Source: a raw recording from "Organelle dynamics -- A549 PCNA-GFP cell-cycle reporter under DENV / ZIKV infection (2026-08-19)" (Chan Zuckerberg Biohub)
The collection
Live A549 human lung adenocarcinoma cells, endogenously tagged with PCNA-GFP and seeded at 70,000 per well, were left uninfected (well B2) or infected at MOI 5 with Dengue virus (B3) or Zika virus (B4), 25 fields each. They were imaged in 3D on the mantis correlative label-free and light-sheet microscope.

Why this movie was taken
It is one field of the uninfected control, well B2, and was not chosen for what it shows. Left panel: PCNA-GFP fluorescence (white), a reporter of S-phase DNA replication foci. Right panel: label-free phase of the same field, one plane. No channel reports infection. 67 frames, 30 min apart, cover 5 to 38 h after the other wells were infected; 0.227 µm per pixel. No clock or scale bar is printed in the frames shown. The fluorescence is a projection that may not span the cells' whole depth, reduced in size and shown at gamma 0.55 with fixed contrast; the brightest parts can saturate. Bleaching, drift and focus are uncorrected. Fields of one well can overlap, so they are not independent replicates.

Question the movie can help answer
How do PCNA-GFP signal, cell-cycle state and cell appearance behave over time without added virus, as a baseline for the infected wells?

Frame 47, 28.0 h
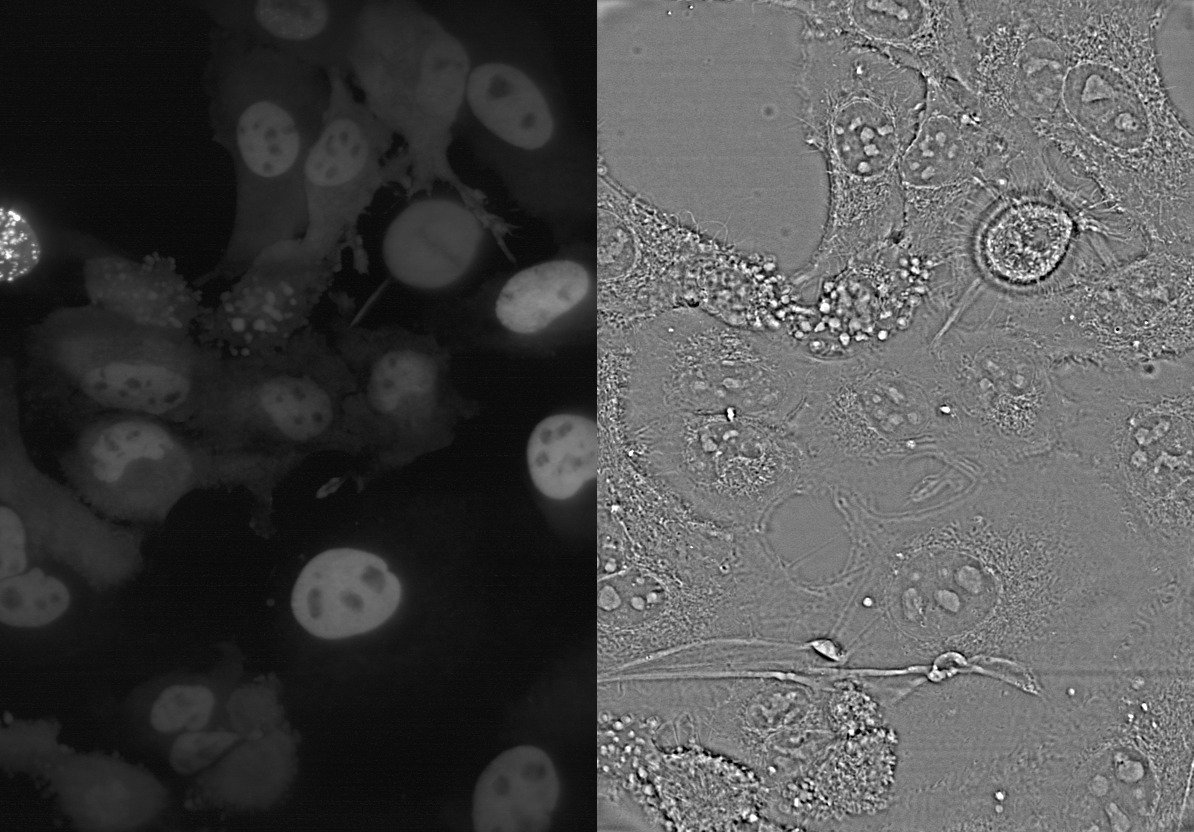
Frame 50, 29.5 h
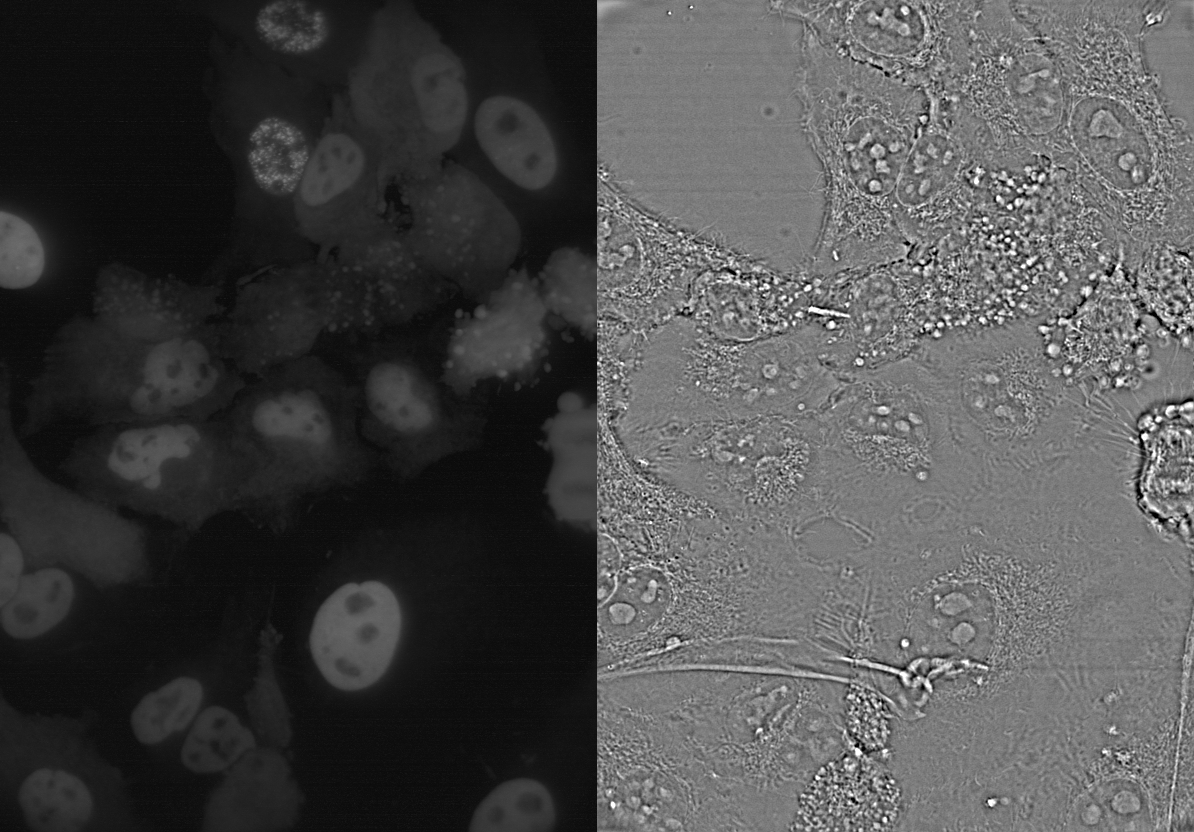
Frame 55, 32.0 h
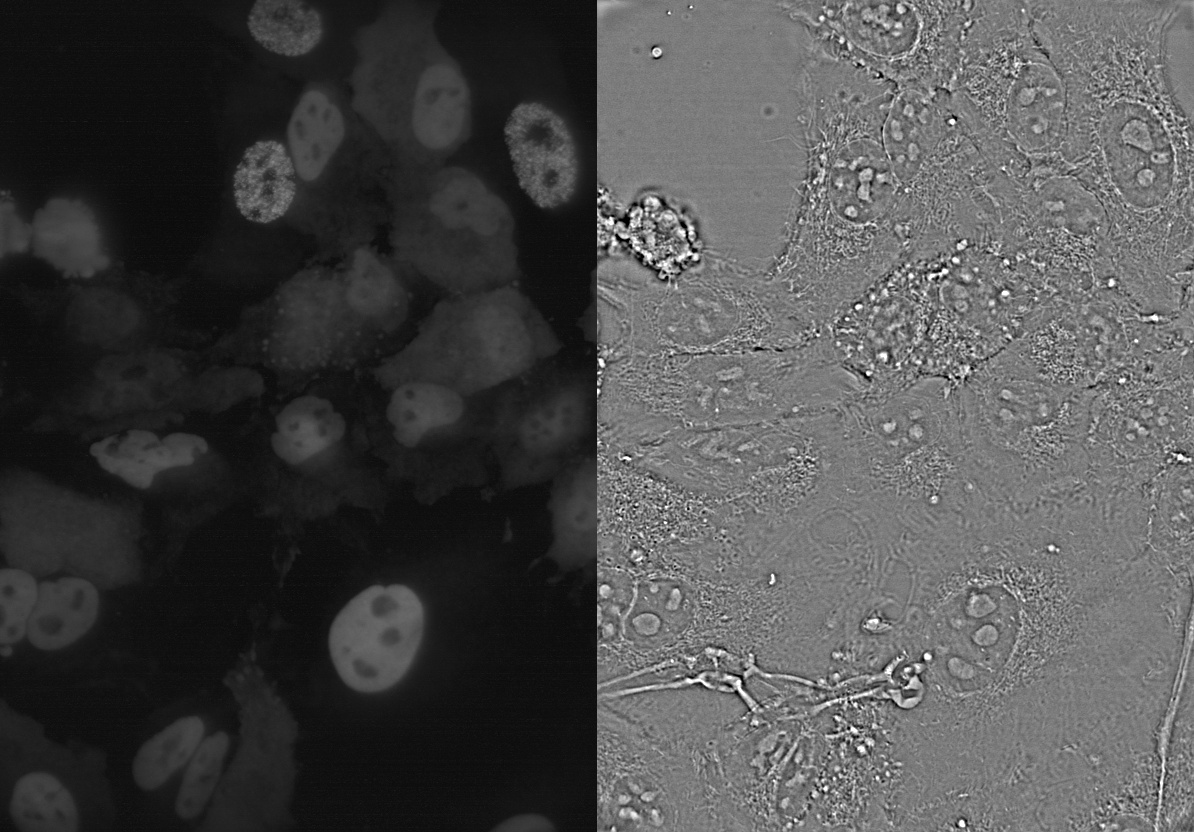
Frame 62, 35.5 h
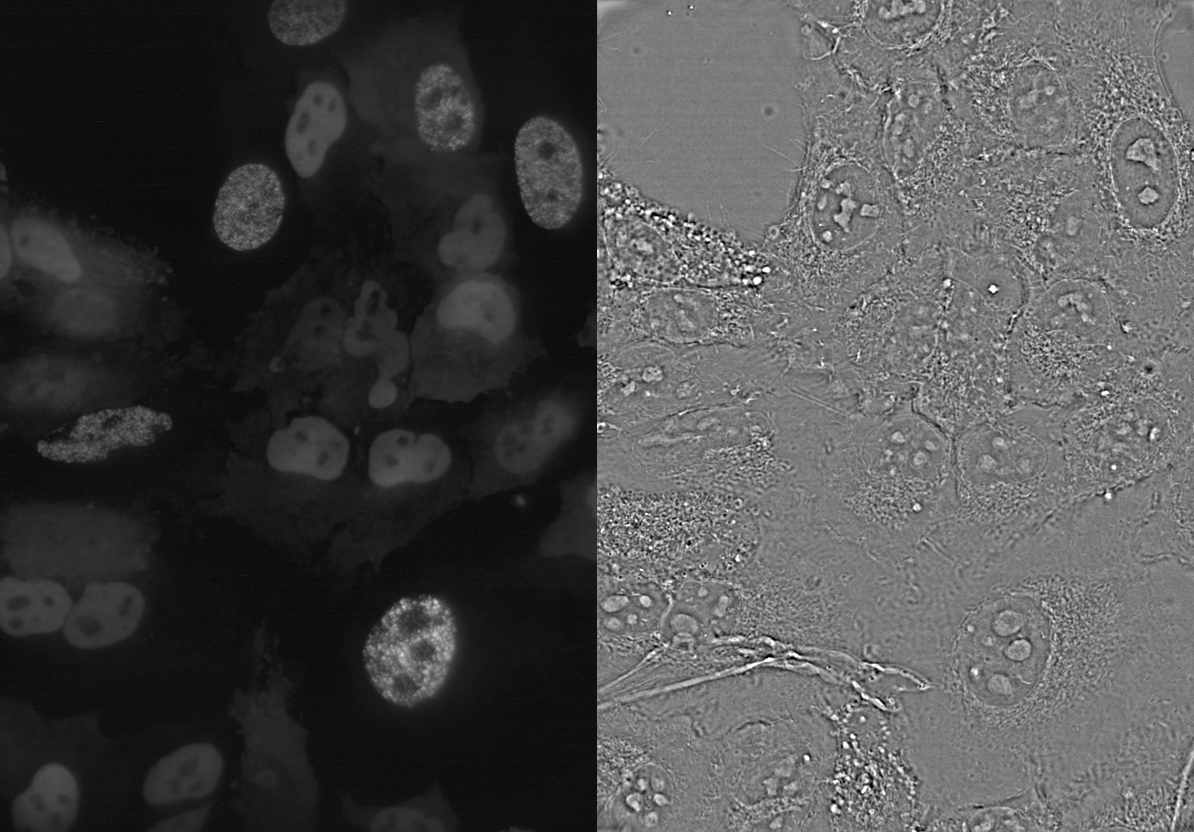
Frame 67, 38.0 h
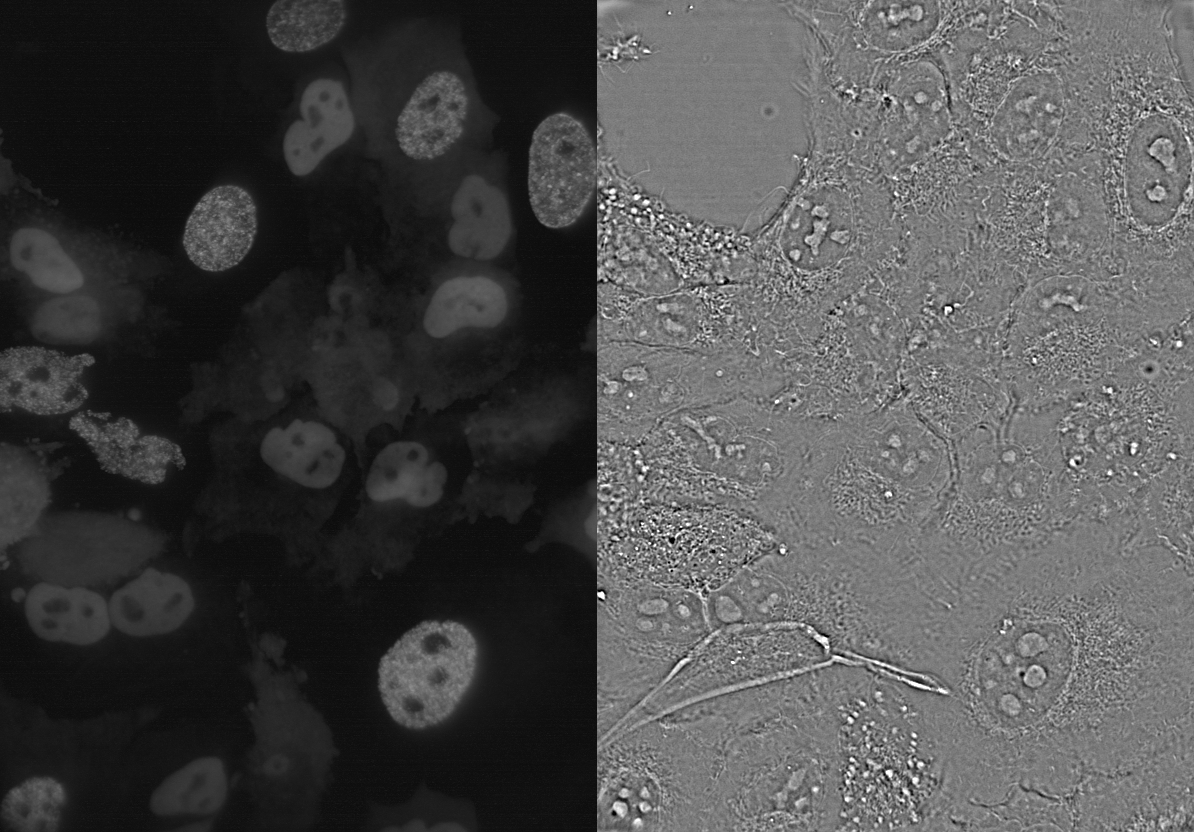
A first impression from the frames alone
The bulb keeps PCNA after the parent nucleus loses it. Seen: the lobed nucleus develops a ring-like end and a necked bulb by 35 h. The bulb swells and stands out at 36 h; at 37 h the main outline is lost while the bulb remains as what looks like two small bright lobes, and a faint trace persists at 38 h. Notes record little change in total PCNA over the area while the cytoplasm rises. Inference: if the main envelope ruptured, a bulb sealed off at the neck would keep its own pool for longer, which a simple focus loss explains less well unless the bulb sits at a different height. The usual expectation is that the lamin-poor bleb ruptures first, so a bulb outlasting the main body would be unexpected.

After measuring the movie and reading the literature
Nuclear bud stays bright after parent leaks
In one of two misshapen nuclei seen to leak in five uninfected fields, part of a ball on a thin neck stayed two to three times brighter than the surrounding cell for at least an hour after the main nucleus lost its PCNA, while in the other the ball emptied with the nucleus.

What cannot be tested comes first. Whether the neck was sealed needs z-slices, an envelope or NLS marker, or photobleaching, and none exists. The case rests on one cell, sampled every 30 min in projection. Of two blebbed nuclei seen leaking in five uninfected fields, the bulb outlasted the main body in one.

The cell is a daughter of a division at frames 47-48 in the uninfected well. Its nucleus was deeply lobed with a ring-like end. About six hours later a ball appeared on a narrow neck. It grew from 4.8 to 7.1 µm across and reached about 1.8 times the parent's PCNA-GFP brightness. A chromatin-poor or simply thicker bulb would both do this.

Between frames 64 and 65 the main nucleus fell from 1.99 to 0.99 times its cytoplasm. The cytoplasm brightened, and the cell's summed signal changed by 5%. The ring and nucleolar holes stayed in place, and three neighbours tracked through the same frames did not dim. The cell did not round up. Interphase envelope rupture is the straightforward reading, although the sum had been rising before the leak, so it is not a strict conservation test.

The bulb did not stay intact. It split and lost 58% of its integrated signal in the same half hour. What remained read 3.0, 2.1 and 1.9 times cytoplasm over the next hour. It dimmed steadily, which fits a retained pool leaking slowly better than refilling after repair. By frame 67 the bulb/main ratio was back to its pre-leak value, so the difference is temporary.

Could the projection have produced this? It can inflate the bulb's brightness through thickness and can mix two overlapping cells. A shift of the main nucleus out of range remains possible (about 12%) but does not explain the cytoplasm rise. Averaging is not involved; 30 min sampling hides the order of events.

In B_2_0043 a similar nucleus leaked between frames 61 and 62 (nucleus/cytoplasm 20 to 2) and refilled, but its bulb emptied with it. This shows that leakage recurs in this well and speaks against a general rule that bulbs survive.

Spontaneous rupture of blebbed cancer nuclei and bleb formation soon after mitosis are known. What is left as new is one case in which a bulb kept nuclear protein after its parent lost it; two key papers could not be opened. For the infected wells, the practical point is that loss of nuclear PCNA also occurs without added virus.

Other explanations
1. The bulb spilled with the parent, and a remnant resealed and refilled first between frames 64 and 65 (about 25%). For: it split and lost 58% of its signal; repair can take under 30 min (review in a check, citing Vargas); the other case emptied. Against: it dims over frames 65-67 instead of refilling.

2. The main nucleus left the projected depth, or the overlapping neighbour confused the readings (about 12%). For: projection may not span the cell; the left neighbour's nucleus also fades, gradually (38.6 to 12.5 over frames 59-65); the total was drifting before the leak. Against: total within 5% at the leak, cytoplasm rise, holes and ring in place.

3. Bulb and main body equally leaky, with the bulb thicker or its PCNA bound (about 8%). For: bulb/main returns to its pre-leak value by frame 67. Against: once the main body equals cytoplasm, a leaky bulb should too; the bulb is smooth, without replication foci.

4. Mitosis or apoptosis (under 3%). Against: about 8.5 h after this cell's division (frames 47-48), no rounding in phase.

5. Saturation, bleaching or spliced frames (under 2%). Against: grey levels well below saturation, loss is local, frame differences normal.

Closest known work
Nearest opened: PMC13761373 (passages read), NLS-GFP in MEFs. Same: blebs usually form within 12 h of mitosis, mostly before rupture, and persist; here the bulb appears about 6 h after division and about 2.5 h before the leak. Differs: no passage read describes a bleb keeping signal while the main nucleus loses it. That order is all that is left as new.

PMC7529418 (review, passages read): spontaneous ruptures in cancer cells, mostly blebbed, usually repaired within 30 min; ruptures assumed to start at blebs. Same kind of event; retention in a bleb not found.

PMC12669966 (targeted passages only): rupture tracking then lamin B1 staining of blebs. Retention not found.

PMC3206950 (passages read): interphase budding making stalked micronuclei. Same: bud on a stalk. Differs: no parent leak with bud retained.

PMC4962089 (passages read): rupture and recovery kinetics with a nuclear reference marker. Same: transient loss and slow recovery, as in B_2_0043. Differs: whole-nucleus readout.

PMC11883270 (abstract only): blebs have about half the DNA density, a possible reason for a PCNA-dense bulb.

Vargas 2012 (PMC3342953) and Denais 2016 (PMC4833568) could not be opened; either could contain this. A last search on buds outlasting nuclei could not be run.

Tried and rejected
Defocus or field-wide dimming: not supported by three tracked neighbours; the fixed-spot neighbour readings in a check were unreliable. Duplicated or spliced frames: none; frame differences 4.2-5.7 over frames 55-67. Mitosis: no rounding. Left neighbour as a second case: its nucleus fades to 11-14 by frames 64-67 while a nearby body reads 26-43 against cytoplasm 5-10, but the body is not clearly one object through frames 64-66 and its origin is unseen, so it is not counted. B_2_0043 bulb ROI missed the bulb at frames 65-67; re-measured as local maximum 20-25 vs nucleus p90 25-36. The frame-64 bulb ROI in a check was off-centre; corrected in checks. Infected B_3_0014 shows widespread rounded, fragmenting cells and is not a clean comparison.

